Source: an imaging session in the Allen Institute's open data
# Somatostatin cells that keep answering a repeated scene, in a mouse that noticed more than it reported

Many neurons in visual cortex respond less when the same thing is shown again. Most of the ten somatostatin (Sst) inhibitory neurons described here did not. Nine of them, taken together, answered a repeated picture as strongly as a fresh one. A pause in the pictures gave them no recovery. When a short film played ten times, four cells roughly doubled or tripled their response within five minutes.

The mouse held a second surprise. It was supposed to lick when the picture changed, and by that measure it performed near chance. Yet it braked sharply on about half of the changes it "missed". It braked least for the two pictures that drove the Sst cells hardest, although a closer look gives no support to the idea that these cells were the cause.

## The cells and the experiment

Sst cells inhibit the dendrites of pyramidal neurons, the main excitatory cells of cortex. Other work shows that they gather excitation from a wide patch of cortex and favour large, high-contrast stimuli (Dipoppa et al., 2018, Neuron; Millman et al., 2020, eLife). The synapses they receive from pyramidal cells strengthen during a train of spikes (Grier et al., 2023, Nature Communications). They inhibit, and are inhibited by, a second class of interneuron, the VIP cells. They are thus well placed to turn sustained local activity into inhibition.

This Allen Institute session imaged one plane 275 micrometres deep in primary visual cortex, about the lower part of layer 2/3, in a five-month-old male mouse. Sst cells made the calcium indicator GCaMP6f, which brightens when a cell fires. The plane yielded ten cell bodies and two thin profiles, probably dendrites, which are treated separately. Response sizes are percentage rises in fluorescence, after allowing for stray light, brain movement and the fading signal of the previous flash. The resting level includes a large background, so these percentages understate the change within a cell.

For an hour, natural pictures flashed for a quarter of a second every three quarters of a second. One picture repeated until it changed to another, and a prompt lick then earned water. An early lick postponed the change. There were 218 changes, five with free water, and 183 flashes were unexpectedly left out. The eight pictures were thoroughly familiar from 48 earlier sessions. Five minutes of grey screen came before and after the task, followed by ten showings of a 30-second film. The mouse was free to run on a disc and did so for 87% of the task.

## What drives the cells

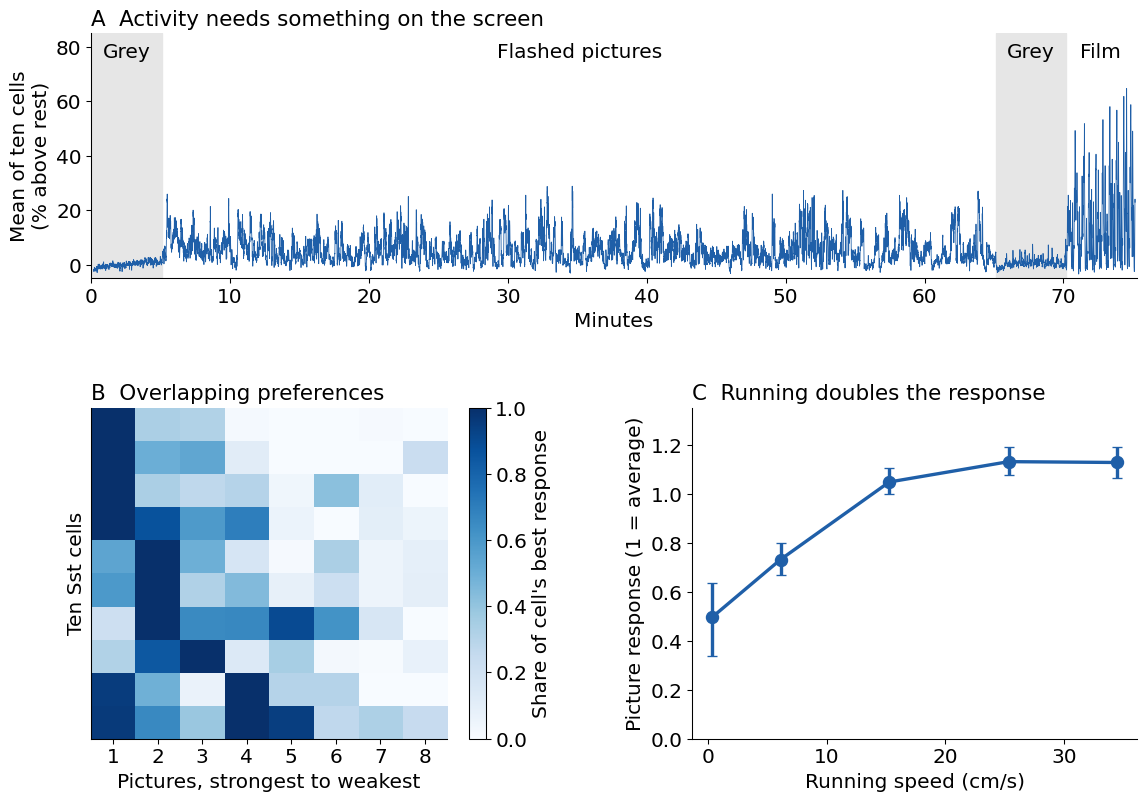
**1. The cells are quiet on grey and largely agree about which pictures are strong.** Eight of the ten cells were clearly active, meaning more than 12% above rest, for under 1% of either grey period, although slow, steady firing would not show. The median cell was that active for 13% of the task and 36% of the film (panel A). Two cells produced bursts during about a tenth of the second grey period, but they did not burst together.

Every cell distinguished among the pictures. Responses to a cell's best picture reached half height 75 to 180 milliseconds after onset. The typical cell gave more than half its best response to only two of the eight pictures, and nine cells kept almost the same preferences through both halves of the hour.

These preferences overlapped heavily (panel B). Seven cells had one of the same two pictures as their favourite. The preferences of two cells correlated at 0.50 on average, against about zero with the pictures shuffled. As a result, the strongest picture raised the group's fluorescence by 13% and the weakest by 1.2%. Enough individuality remained for the ten cells to identify a newly changed picture on 53% of held-out trials, where chance is 12.5%.

The likely reason for the agreement is that neighbouring Sst cells sample overlapping pools of pyramidal cells, which view the same part of the scene. Inhibition from this source probably varies greatly between pictures, even when all are equally familiar.

**2. Running amplifies a visual response, and gaze reshapes it.** Picture responses were 2.3 times larger during fast running than at a standstill (95% confidence interval 1.8 to 3.4). The effect levelled off at about 15 to 25 centimetres per second (panel C) and was individually reliable in seven cells. At matched moments of the film, running raised activity 1.9-fold. On grey it shifted the group by no more than about one percentage point.

The amplification survived when pupil size or gaze direction was held within a narrow range, and it was larger when moments with licking or brain movement were excluded. During fast running, a large pupil added nothing over a small one.

One well-known model has running excite VIP cells, which then silence Sst cells. These cells instead support reports that running enhances Sst activity during vision (Pakan et al., 2016, eLife; Dipoppa et al., 2018). Probably their excitatory input grows during running by more than any added inhibition.

In this mouse, which seldom stood still, gaze accounted for more than speed did. For a given picture, horizontal eye position predicted 19% of the average cell's flash-to-flash variation, and running speed 6%. The same shift of the eye could raise a cell's response to one picture and lower it to another, probably by bringing different features into the cell's view.

## What repetition does

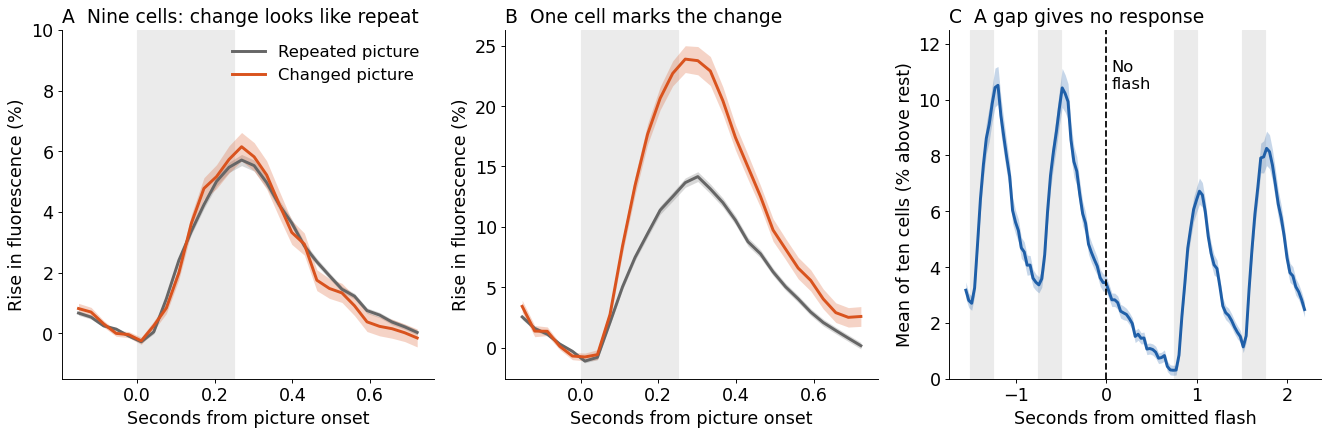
**3. Most cells treat a change like a repeat, but one marks it.** In nine cells together, the response to a changed picture was 0.98 times the response to its fifth through tenth flashes (interval 0.87 to 1.09; panel A, where grey bands mark the flashes). Individual ratios ran from 0.5 to 1.2, with the lowest depending on trials with brain movement. The group's response rose by about 13% on the second to fourth flashes and then eased back. From the sixteenth flash onward, it still gave 94% of its first response.

The tenth cell responded 1.58 times as strongly to a change (interval 1.45 to 1.72; panel B). Its extra response appeared by 100 milliseconds and was gone by the next flash. It was nearly as large on trials when the brain stayed still. It occurred whether or not the mouse braked, and was absent when the mouse braked without a change, so it followed the screen and not the action.

This cell may also carry a trace of the previous picture. A change away from one of its favourite pictures gave 2.7 times the usual response to the incoming picture, compared with 1.45 times after the other seven. Fresh, unadapted input can explain a general boost at changes. The additional boost could mean that one picture left the cell or its inputs primed. But that picture also left the most calcium behind, and the indicator may exaggerate responses that start from a raised level.

One observation warns against calling change signals rare in this class. The diffuse glow between cell bodies, which should come largely from labelled axons and dendrites, was 1.4 times as responsive to changes as to repeats. Other Sst cells, outside this plane, may resemble the exception. The exception could also be a different kind of neuron: this mouse line labels a few fast-spiking interneurons, about 2 to 3% of labelled cells in this area and layer (Hu et al., 2013, Frontiers in Neural Circuits).

**4. A missing flash brings neither a response nor a recovery.** When an expected picture failed to appear, no cell's average signal rose. The group decayed almost to its grey-screen level (panel C).

A fatigued pathway should answer more strongly after this rest, which lengthened the blank from 0.5 to 1.25 seconds. Instead, the next response was 24% smaller than the one before the gap (interval 15 to 31%). Nine of ten cells moved in that direction, the change-marking cell being the exception again. The reduction held at matched running speeds and had mostly gone one flash later. The mouse itself reacted to the returning picture, braking and jolting the brain about twice as often as usual; without a jolt, the reduction was nearer 15%.

Its size also depends on allowing for the decay of earlier calcium. The simple rise from the level just before the flash was only 4% smaller, which is within chance. The firm conclusion is that the rest did not help, and the probable one is that it weakened the response.

Other mice in this task offer a mechanism. With familiar pictures, VIP cells ramp up between flashes and climb further during an omission (Garrett et al., 2020, eLife). The returning picture would then meet Sst cells under unusually strong inhibition. VIP cells were not recorded here, and a loss of facilitation at excitatory synapses during the pause could contribute too.

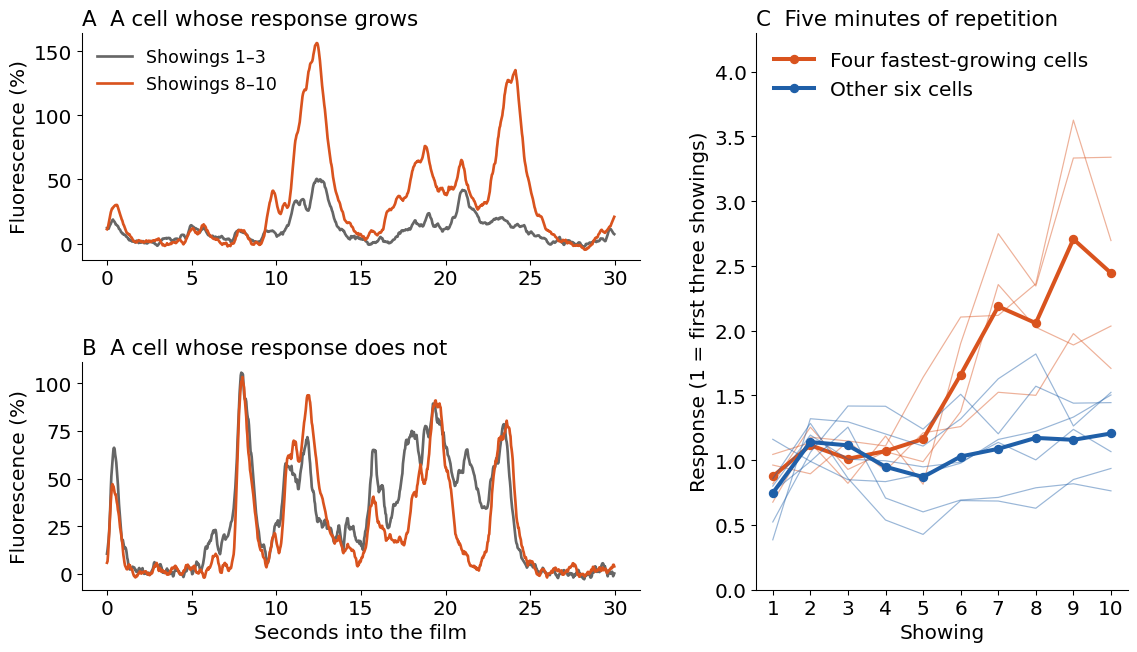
**5. Over minutes, a repeated film recruits some cells more and more.** In four cells, the last three showings evoked 1.7, 2.0, 2.9 and 3.0 times the activity of the first three (panel A shows one). Each trend exceeded what shuffled showing orders produced (p below 0.01), after allowing for running, pupil and gaze. Most of the rise came after the fourth or fifth showing, more than two minutes in (panel C). The other six cells ended between 0.8 and 1.5 times their starting level (panel B shows one), three of them with weaker upward trends. The whole group gained 31%.

The mouse was not simply becoming more aroused. It ran at about 14 centimetres per second both early and late, and its pupil narrowed by 3%. Nor were the cells drifting into better focus, as some did during the task: resting brightness in the four changed by no more than 7%. Gaze did shift. Among the limited moments matched for film scene, speed and horizontal gaze, the four still grew 1.4- to 2.7-fold.

The change-marking cell was one of the four. The same neuron therefore lost response when a picture repeated within a second and gained response when a film repeated over minutes. At least two processes with opposite signs seem to act on it.

Sst cells are known to become more active as a grating grows familiar over days (Hayden et al., 2021, Journal of Neuroscience). Over seconds, some Sst cells sensitize to a sustained stimulus while others depress (Heintz et al., 2022, Nature Communications). The growth here falls between those timescales. A reasonable guess is that excitation onto some Sst cells strengthens, or inhibition from VIP cells wanes, as the film repeats. Only one film was shown, and the mouse may have seen it on earlier days, so learning of that film cannot be separated from a general build-up under strong stimulation.

## The changes the mouse "missed"

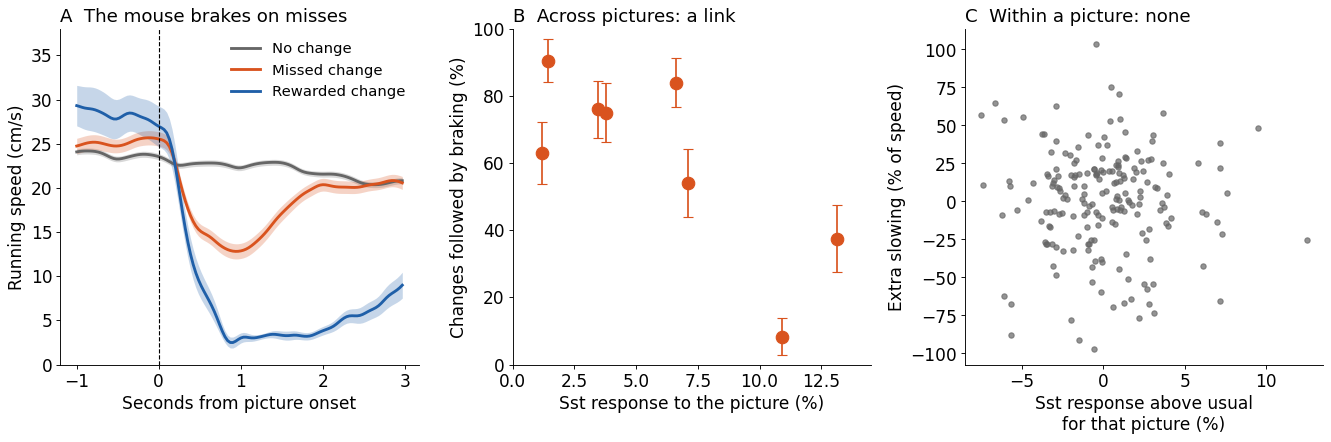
**6. The mouse reacted to many changes, least often for pictures that strongly drove Sst cells.** It licked often, cutting short 628 of 876 trials by licking early. Yet it licked in time on only 20 of 213 scored changes (9%), much like its 2 of 30 on sham trials with no change. Its running tells a different story (panel A). On missed changes, mean speed fell from 25 to 14 centimetres per second, beginning about 200 milliseconds after the new picture. When already running, the mouse at least halved its speed on 55% of misses, against 15% of sham trials and 14% of comparable repeats.

Some misses were simply slow answers. A lick came within three quarters of a second after the deadline on 20% of them, against 9% of comparable repeats. Licks came with a small jerk of the brain, and a similar jerk occurred on 61% of misses but only 13% of sham trials, so the mouse may also have begun licks that never reached the sensor. A miss here often did not mean a failure to see. The Sst cells identified the new picture on 53% of misses, about as well as on the 25 rewarded changes.

Braking depended strongly on the incoming picture, ranging from 8% to 90% of changes. It followed 23% of changes to the two strongest Sst pictures and 73% of changes to the other six. Across the eight pictures, Sst response and braking correlated at −0.76 (p = 0.03; panel B). The Sst responses in this comparison came from repeated flashes, so braking at the change cannot have produced them.

It is tempting to conclude that strong Sst inhibition hides a change, since artificially activating these cells impairs contrast detection (Cone et al., 2019, eNeuro). Three results argue for caution. For a given picture, a larger Sst response on one trial did not predict less slowing (correlation with retained speed 0.04 across 194 changes; panel C). The link across pictures rests on eight points, and their rank order alone falls short of significance. And the contrast faded, from 13% versus 80% braking in the first half hour to 41% versus 61% in the second, while the two pictures remained the strongest Sst stimuli. Some property of the pictures may well govern the cells and the behaviour separately. Brightness is one candidate: pictures that leaked more light into the microscope drove the cells more (correlation 0.67) and drew less braking (−0.67).

Braking also created false change signals. One cell fell quiet about half a second after changes, but it did the same whenever the mouse braked. Another appeared to prefer changes because the jerk shifted it into brighter focus, as also happened during licks on the grey screen.

## What the cells share, and what they do not

**7. Cells that like the same pictures also fluctuate together.** From one flash of a given picture to the next, virtually all 45 pairs of cells tended to rise and fall together. Their mean correlation was 0.20, against less than 0.01 when their records were shifted in time. Running, pupil, gaze and brain movement explained little of this, leaving 0.18. The cells formed one loose group, with a single shared fluctuation carrying 27% of their remaining variation and no clear second group.

Pairs with more similar preferences were more strongly coupled (rank correlation 0.62), whereas distance mattered little (−0.16). Coupling was 0.24 when a picture drove both cells and 0.05 when it drove neither. On grey it was about 0.01. Weak signals are harder to correlate, and shared activity too small to raise calcium would be invisible. Even so, the simplest reading is that each picture engages its own pool of pyramidal cells, whose fluctuations pass to the Sst cells it feeds.

**8. Two thin profiles behaved unlike any cell body.** One gave large transients on 111 of 578 flashes of a single picture and on none of the 4,037 other flashes. Gaze largely decided when. It responded on 74% of that picture's flashes when the eye was in the most extreme fifth of its positions to one side, and never in the opposite two fifths. What looked like unreliability was probably a sharp requirement for a feature to fall on the right part of the retina.

The other responded after pictures ended, chiefly three of them, peaking about 270 milliseconds into the blank. This response depended on running, averaging 3% at a standstill and 11% at speed. It climbed from 2% after a picture's first flash to 8% after the fifth, but much of that climb followed the mouse speeding up again after braking. When the mouse was running briskly, only the first flash stood out as weak. Unlike the cell bodies, this profile was also often active during the opening grey screen. The parent cells of both profiles are unknown. They may be dendrites with local signals of their own, or belong to Sst cells of other kinds.

## What this adds up to

In this one patch of one mouse, Sst activity depended mainly on which picture was present, where the eye pointed and whether the animal was running. It persisted through repetition and in some cells built up over minutes. If nearby pyramidal cells adapt while this inhibition holds steady, the balance would tilt toward inhibition for as long as a scene stays the same, and an unexpected gap would briefly relax it. That is a hypothesis about cells that were not recorded. Ten neurons show that these response types can sit side by side, but not how common each one is.

